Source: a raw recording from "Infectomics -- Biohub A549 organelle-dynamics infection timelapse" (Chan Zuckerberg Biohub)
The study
Live A549 human lung adenocarcinoma cells carrying fluorescent reporters are imaged in 3D over time on a light-sheet and label-free microscope, with dengue virus or uninfected.

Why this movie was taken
It is one of 45 dengue fields (MOI 5), this one from well A3; 9 fields are uninfected controls (well A1). The collection records organelle and reporter behaviour during infection; no field was chosen for what it shows. Left: fluorescence, green = G3BP1 (cytosolic; gathers in stress granules), magenta = pAL40, a viral infection reporter. From general knowledge, not the record, such flavivirus sensors are anchored in the endoplasmic reticulum and move into the nucleus once cut by the viral protease. Right: label-free phase of the same field, one plane. 67 frames, 30 min apart, 5 to 38 h after infection (taking the archive's 'hours post perturbation' as the first frame); 0.227 µm per pixel. Fluorescence is a projection that may not span the cells' depth, shown at gamma 0.7 with fixed contrast; bright parts can saturate. Bleaching, drift and focus are uncorrected. No clock is printed.

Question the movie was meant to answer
Do the distributions of G3BP1 and the infection reporter, and the cells' shape and number, change over this period, and if so when and in which cells?

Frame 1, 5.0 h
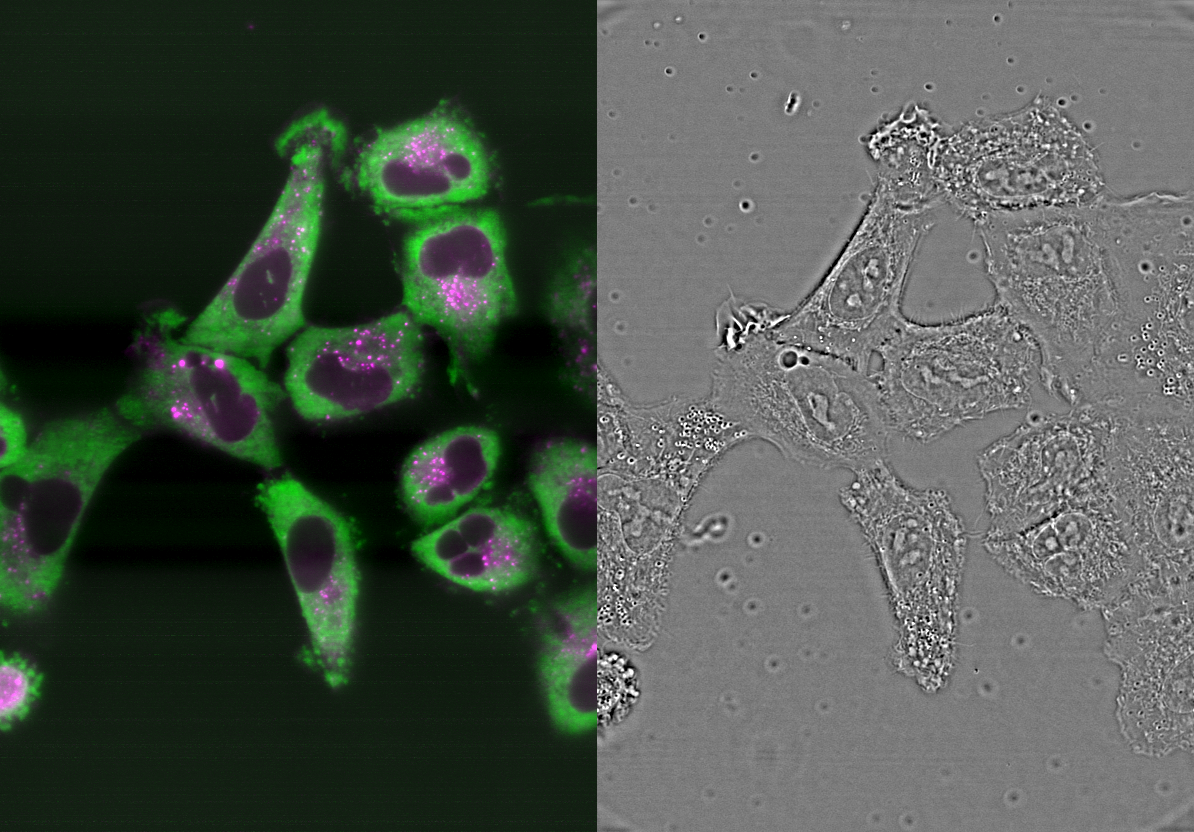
These A549 lung epithelial cells carry two reporters, one for the stress response and one for the virus. G3BP1 is an RNA-binding protein that is normally spread through the cytosol. When translation initiation stalls and untranslated mRNA accumulates, it condenses with that RNA into stress granules. Dengue virus translates and copies its RNA on ER membranes, and other work suggests that flaviviruses often suppress these granules. pAL40 should report the infection itself: if it works like similar sensors, viral protease releases it from the ER and it enters the nucleus.

At 5 h neither response is evident. G3BP1 fills the cytosol smoothly and is excluded from nuclei, with no granules; the thin G3BP1 streaks within two nuclei are probably cytoplasm in folds of the nuclear envelope. pAL40 lies mostly in puncta clustered beside the nucleus, with only faint nuclear signal. That looks more like Golgi, endosomes or lysosomes than an ER network, so some reporter may be trafficked or degraded there. This early, viral protease is probably still scarce, and the frame cannot show which cells are infected.

Most cells are spread and attached, with distinct nucleoli in phase. Several have lobed or divided nuclei, a pre-existing irregularity to discount later. One rounded, rough-surfaced cell with strong pAL40 signal is the exception, either dying or poorly attached.

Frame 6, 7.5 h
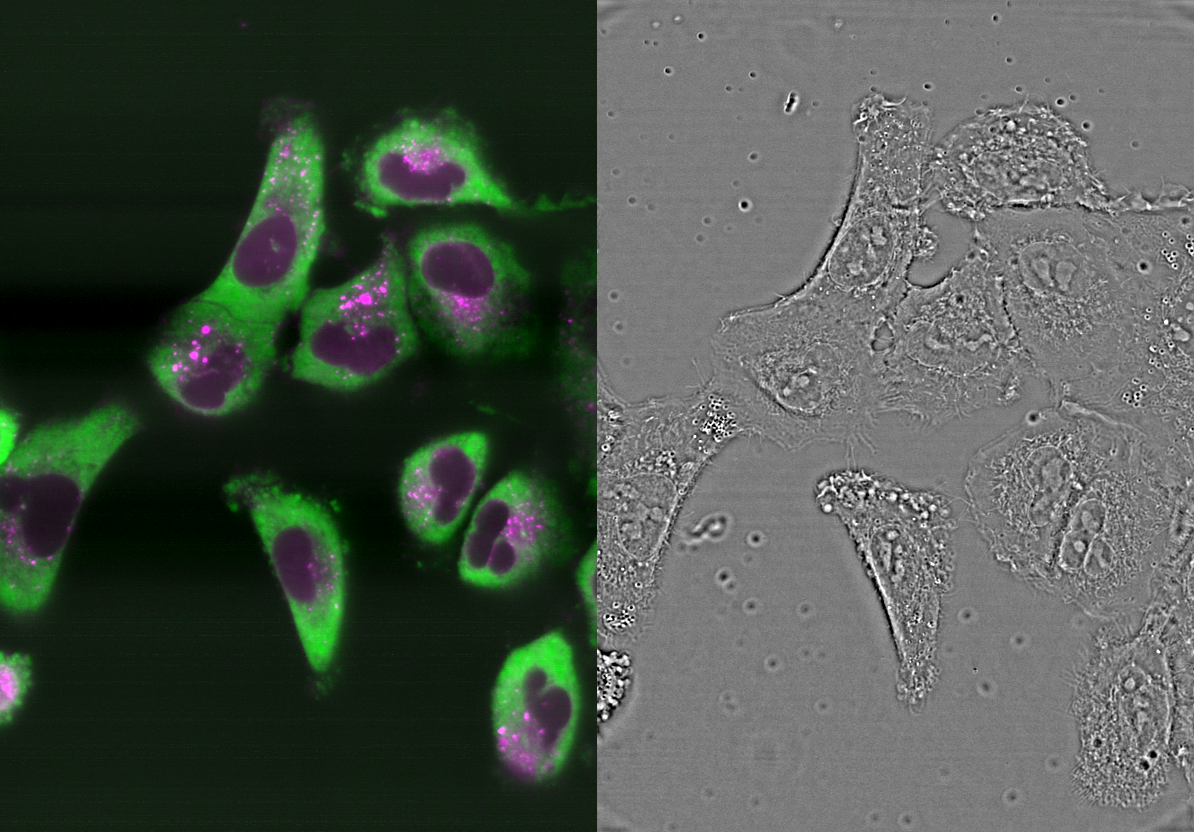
The cells spent this interval crawling, ruffling and taking up fluid, with no visible stress response to virus. The elongated lone cell pulled away from the cluster above, leaving thin retraction fibres at 6.5 h, and then broadened a ruffling front at that end. Another cell moved fully into view from the field's edge. I see no division or new death, and the rounded cell has not reattached.

One cluster cell ruffled strongly at 5.0 h and carried large clear vacuoles at 5.0 to 5.5 h, which were gone by about 7 h. That timing suggests macropinosomes that shrank or fused with lysosomes. Bright pAL40 droplets sat beside them, and its neighbour's puncta look larger and more clustered by 7.5 h. This favours an endolysosomal pool, so brighter puncta need not mean infection.

Nuclear pAL40 gains only slightly. In the elongated cluster cell it was about 0.6 of the perinuclear signal at 5.0 h and roughly equals it by 7.5 h, and the lone cell's nucleus also brightens a little. This could be the first reporter released by viral protease, but it is small enough to need persistence. G3BP1 remains smooth and granule-free, so any infection is at an early stage.

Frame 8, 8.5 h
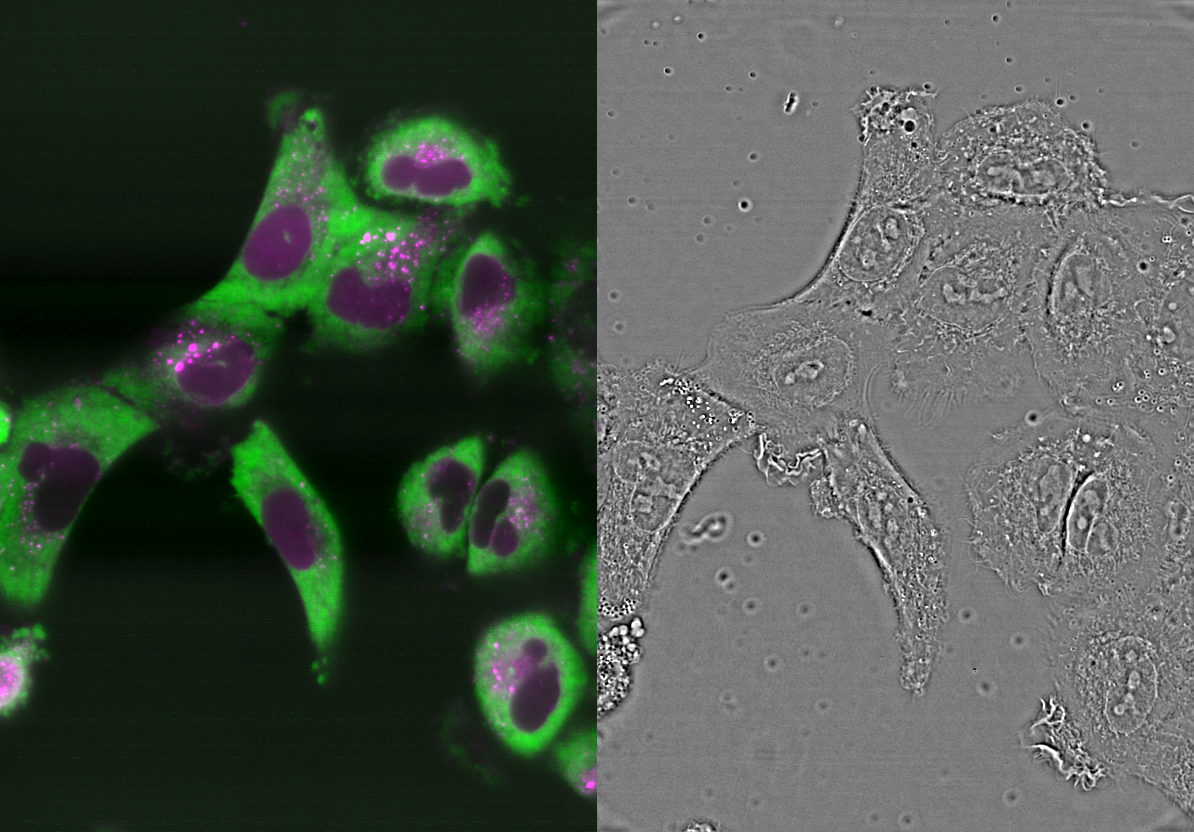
The cells are still mainly remaking contacts, while the first sign of reporter release is emerging. In the upper cluster, the elongated cell and its indented-nucleus neighbour pushed ruffling edges into the gap between them by 8.0 h and had closed most of it by 8.5 h. The left-edge cell now meets the cluster, and the lone cell, its G3BP1-filled, beaded front smoothed out, has come up against the cluster's lower margin. A ruffle beside that site contains little G3BP1, as expected for thin, actin-driven membrane. The lower-right cell also threw out a strong ruffle. A sharp ridge has risen between the paired cells, probably from tension or crowding at their junction.

The indented-nucleus cell's pAL40 puncta spread out from a tight clump, consistent with mobile endolysosomes. Nuclear pAL40 in the elongated cell has now risen to nearly twice its perinuclear signal, and the indented-nucleus cell shows a similar ratio. A local ratio largely discounts cell thickness, so this probably reflects release and nuclear import; a similar ER-anchored dengue sensor begins to enter nuclei at about 8 h after infection [PMC9640912]. The paired and lower-right nuclei remain darker than their cytoplasm. G3BP1 forms no granules. The rounded cell bears larger blebs but stays attached, so dying and poor attachment remain equally possible.

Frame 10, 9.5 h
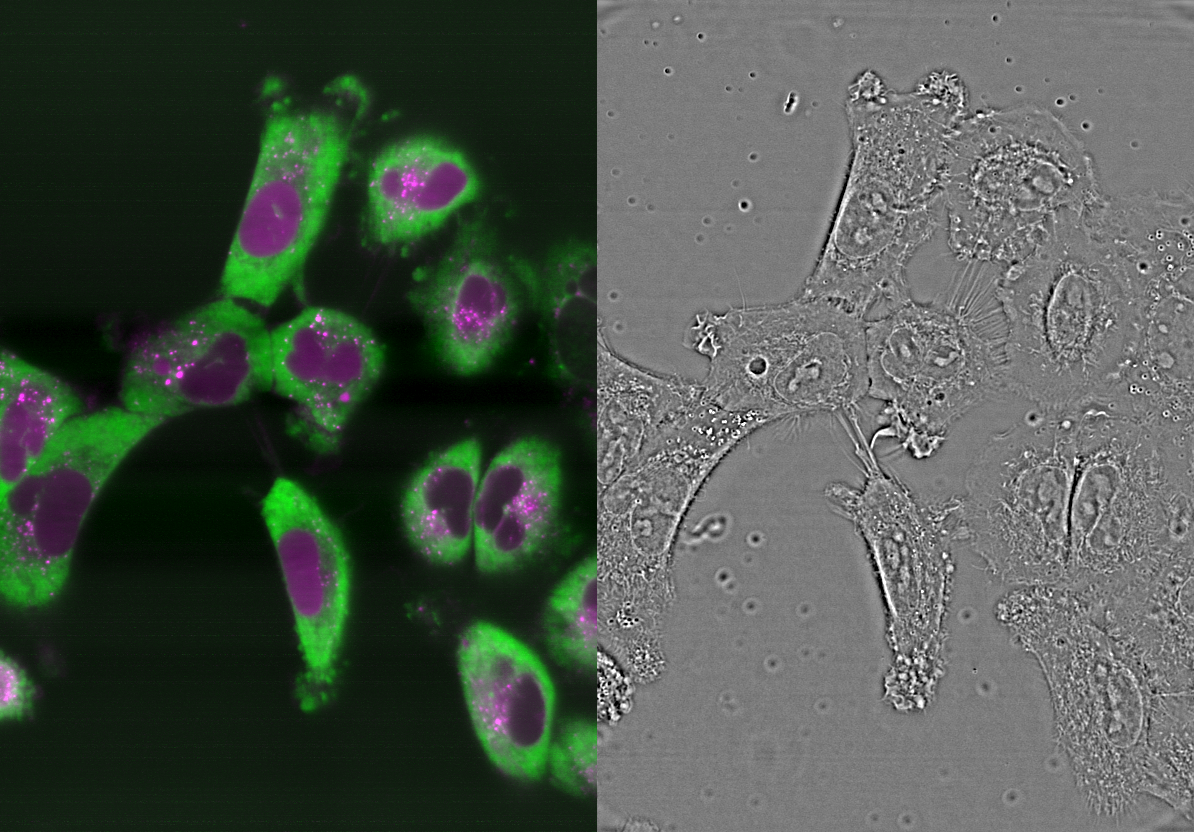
The cluster is loosening as its cells repolarise. The indented-nucleus cell had opened a gap from the elongated cell by 9.0 h while ruffling at its lower margin, then contracted that way, leaving taut retraction fibres to its right-hand neighbour. Its pAL40 puncta moved from a pool above the nucleus to around it and into the new front, as endolysosomes often do when a cell repolarises. The lone cell let go of the cluster by 9.5 h, still tethered by fibres, so that contact was transient. A punctate cell has moved in at the left edge.

The cluster cell ruffled at 9.0 h and by 9.5 h held one large vacuole that coincides with a diffuse pAL40 disc. This supports macropinosomes merging with a pAL40-containing endolysosomal pool.

Nuclear pAL40 looks somewhat stronger in the elongated, indented-nucleus and lone cells than in the cluster or paired cells. Contraction could thicken two of them, but the elongated cell has broadened, so it is the one to follow. G3BP1 remains granule-free; its bright patches at 9.0 h were thick ruffles.

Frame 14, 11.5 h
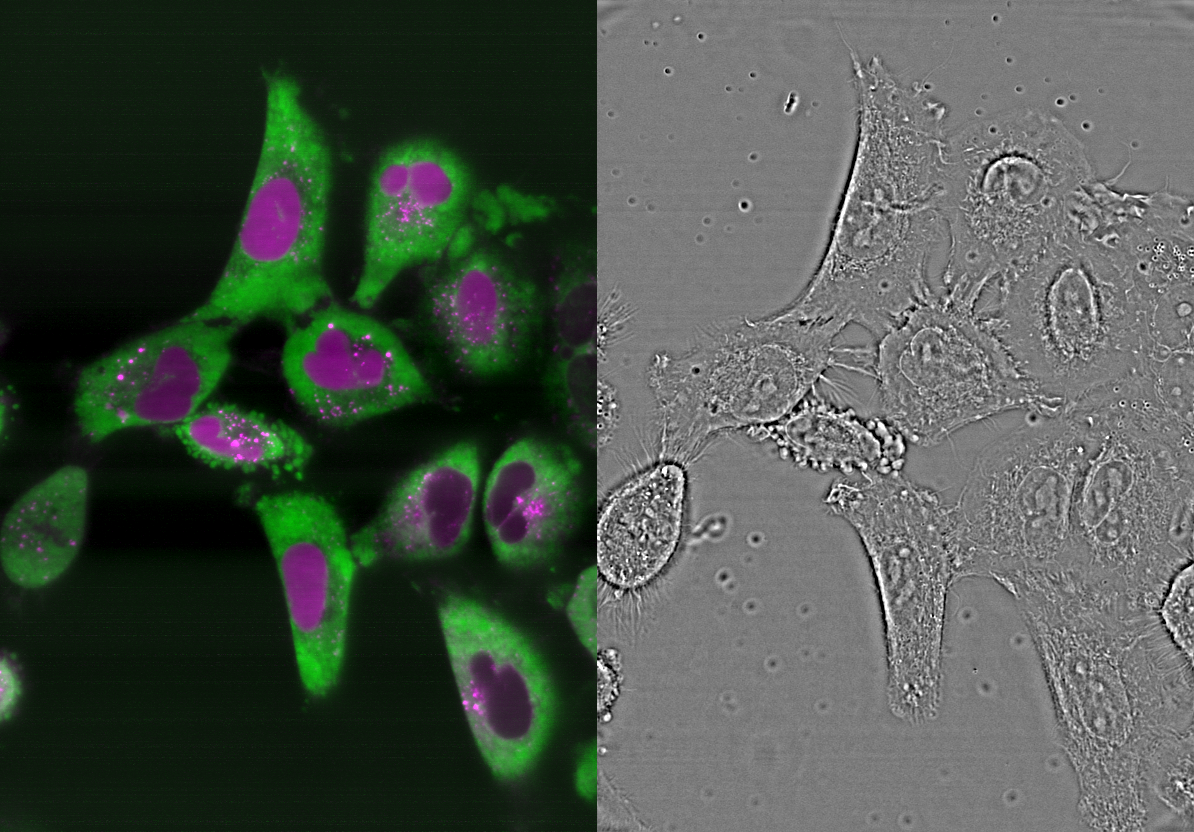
The left-edge cell has probably entered mitosis. It was still spread at 11.0 h, but by 11.5 h it had rounded into a bright-rimmed teardrop on retraction fibres. Nuclear pAL40 is gone and a dark band crosses the G3BP1-filled interior, as expected if the envelope has broken down and chromosomes exclude the reporter. Its weaker G3BP1 may reflect height beyond the projection; division would settle this.

The punctate cell squeezed between the cluster cell and left-edge cell at 10.0 to 10.5 h, emerging compact and blebbing by 11.0 h. It then lengthened along the cluster cell, so these blebs suggest cortical contraction during movement, not death. The indented-nucleus cell also blebbed, then respread.

Nuclear pAL40 has persisted or strengthened in the elongated, indented-nucleus and upper-right cells, while the paired and lower-right nuclei stay dark. This strengthens the case for protease cleavage, though cell shape and reporter level could still contribute. G3BP1 forms no granules.

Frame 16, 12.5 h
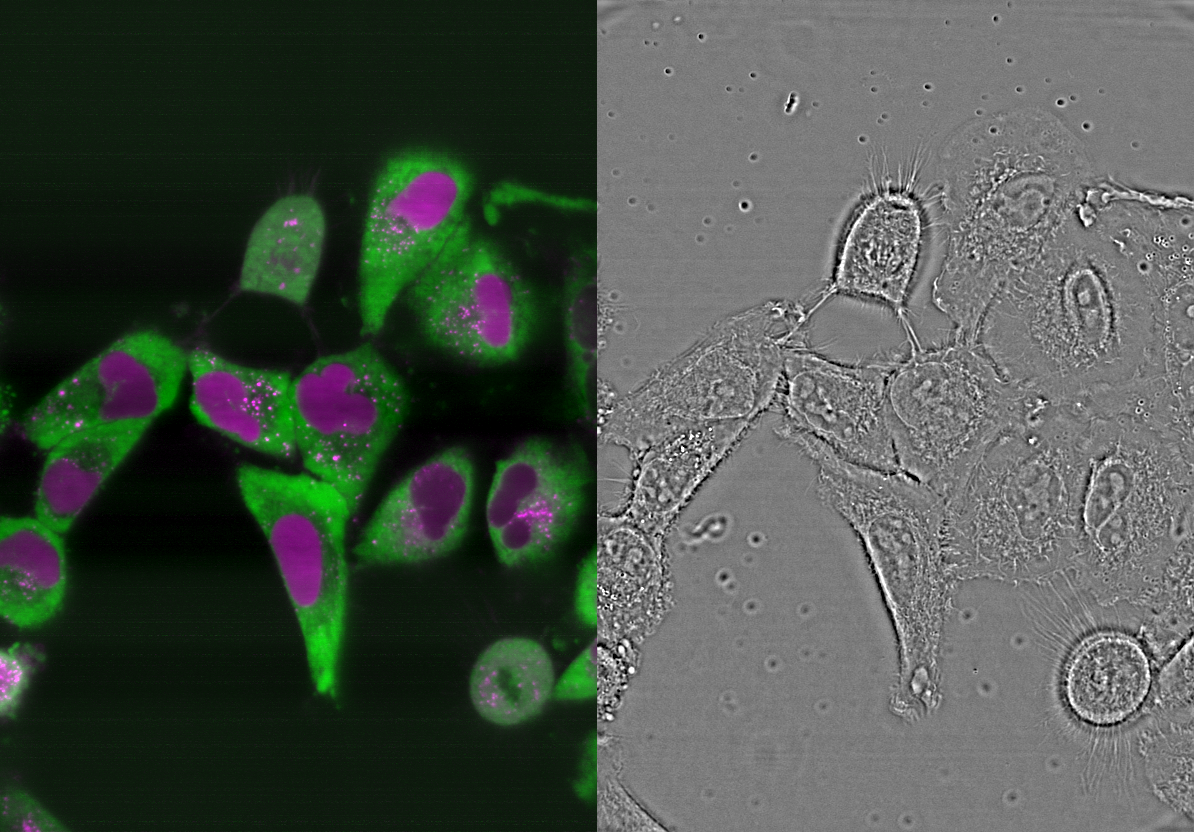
Mitosis is confirmed in the left-edge cell, and two more cells now appear to be entering division. By 12.0 h its cytoplasm had split into two daughters, and by 12.5 h both had spread against their neighbours. Their nuclear pAL40, small and dim at 12.0 h, is larger and brighter at 12.5 h, probably because a soluble reporter pool is re-imported once the envelope reseals. Their G3BP1 brightened as they flattened, so its weakness at 11.5 h was mainly geometric. A cell cut by the right edge, which had rounded on retraction fibres with dimmed G3BP1 at 11.5 h, was pinched in two by 12.0 h and probably divided as well.

The elongated cell and the lower-right cell both rounded on retraction fibres by 12.5 h, losing their nuclear boundaries; the latter has a dark central patch, probably chromosomes. One had bright nuclear pAL40 and the other a dark nucleus, so nuclear reporter, whatever its cause, does not prevent apparent mitotic entry. The elongated cell's loss of nuclear signal reflects envelope breakdown, not reversal of cleavage.

The punctate cell lost its blebs and spread between the cluster and indented-nucleus cells, again arguing against death. G3BP1 remains granule-free.

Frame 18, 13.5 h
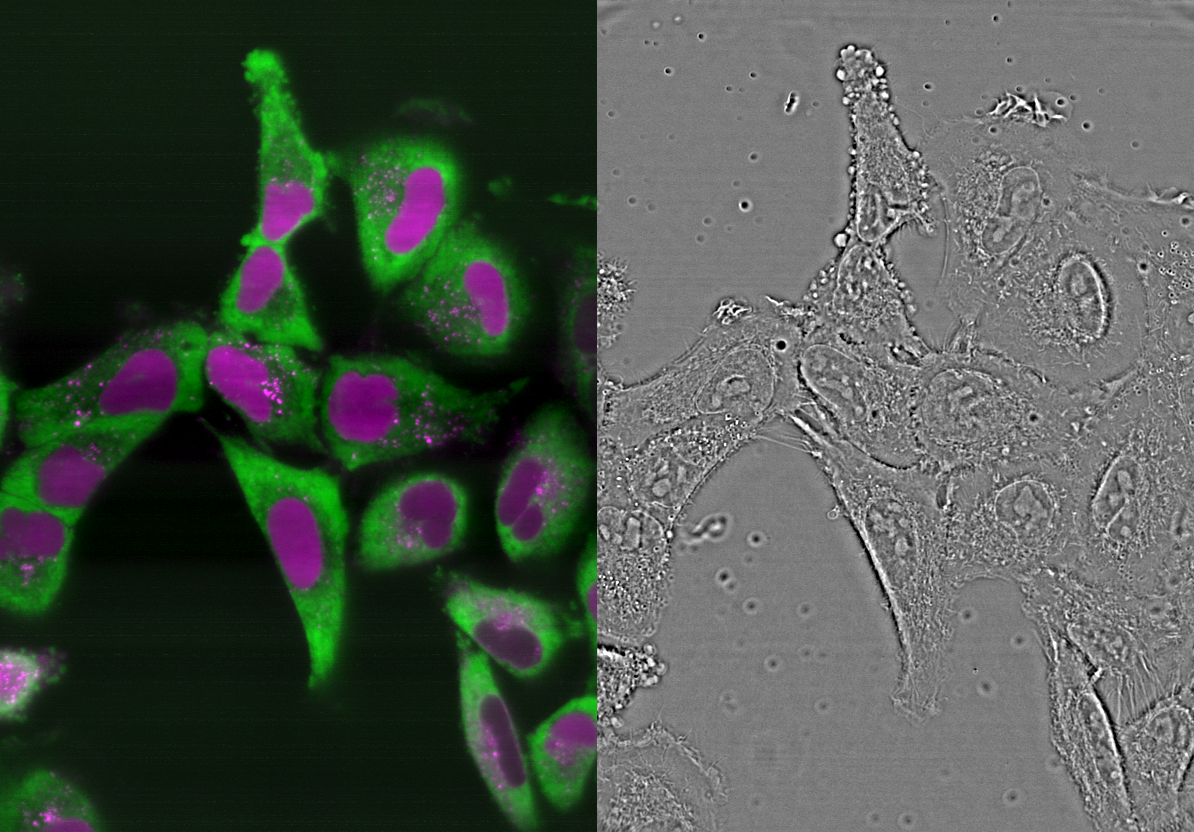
Both rounded cells have completed division, confirming the mitoses inferred at 12.5 h. Each had two separated daughters by 13.0 h, and these elongated against the substrate by 13.5 h. The elongated cell's daughters remain joined at a narrow neck, probably around the midbody, while the outer one extends a blebbing tip, more likely post-mitotic respreading than death.

Their nuclei differ as their mothers' did. The elongated cell's daughters regained clear nuclear pAL40 by 13.0 h and strengthened it by 13.5 h, whereas the lower-right cell's daughters re-formed nuclei that still exclude most of it. Both pairs flattened over the same hour, so shape alone is a poor explanation; an inherited pool of soluble, importable reporter fits better. Viral cleavage could supply that pool, but reporter expression could also differ.

The indented-nucleus cell repolarised rightward, its pAL40 puncta shifting into the new extension. G3BP1 remains granule-free, including in all four daughters.

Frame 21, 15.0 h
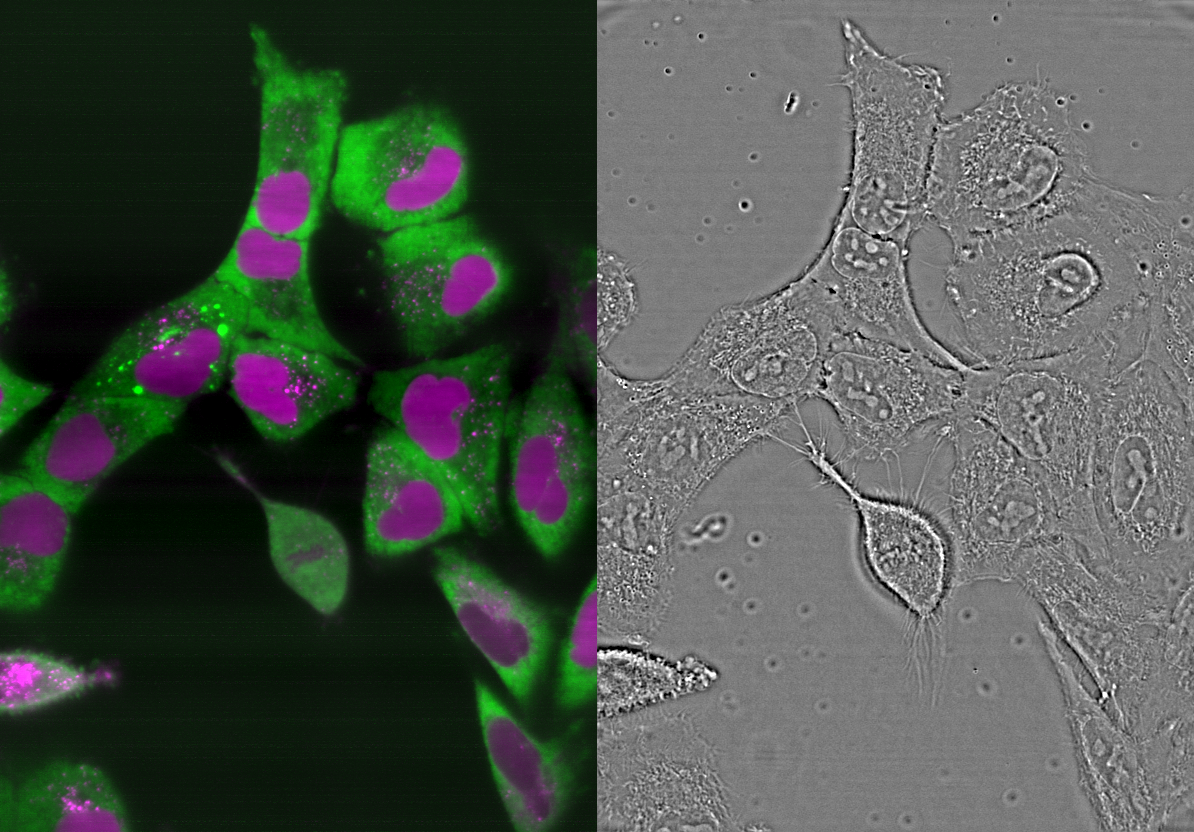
The cluster cell, now at the left of the group and touching the elongated cell's inner daughter, has begun condensing G3BP1, the first such response in this field. Its G3BP1 was smooth at 14.0 h, then formed one large and several small foci by 14.5 h and more, brighter foci by 15.0 h, while its surrounding cytosol looks dimmer, consistent with recruitment from the soluble pool. These are probably stress granules, perhaps from dsRNA sensing by PKR, although aggregation is possible. Its neighbours stay smooth, arguing against a field-wide stress. Its nucleus is dimmer in pAL40 than those around it, yet that signal has more than doubled since 5 h and is several times its perinuclear level, so it too has probably released reporter; infection is a plausible trigger but not shown to be the cause.

Nuclear pAL40 has risen in the formerly dark paired cells; thickening may contribute in the left one, whose G3BP1 also brightened. The lower-right cell's daughters stay dimmer.

The lone cell, still spread at 14.5 h, rounded on retraction fibres by 15.0 h, its nuclear pAL40 dispersed and a dark bar inside, probably a metaphase plate. The elongated cell's outer daughter stopped blebbing and spread, supporting post-mitotic recovery. The rounded, punctate left-edge cell seen since 5 h has also spread into a spindle, so it was poorly attached, not dying; its nucleus remains dark.

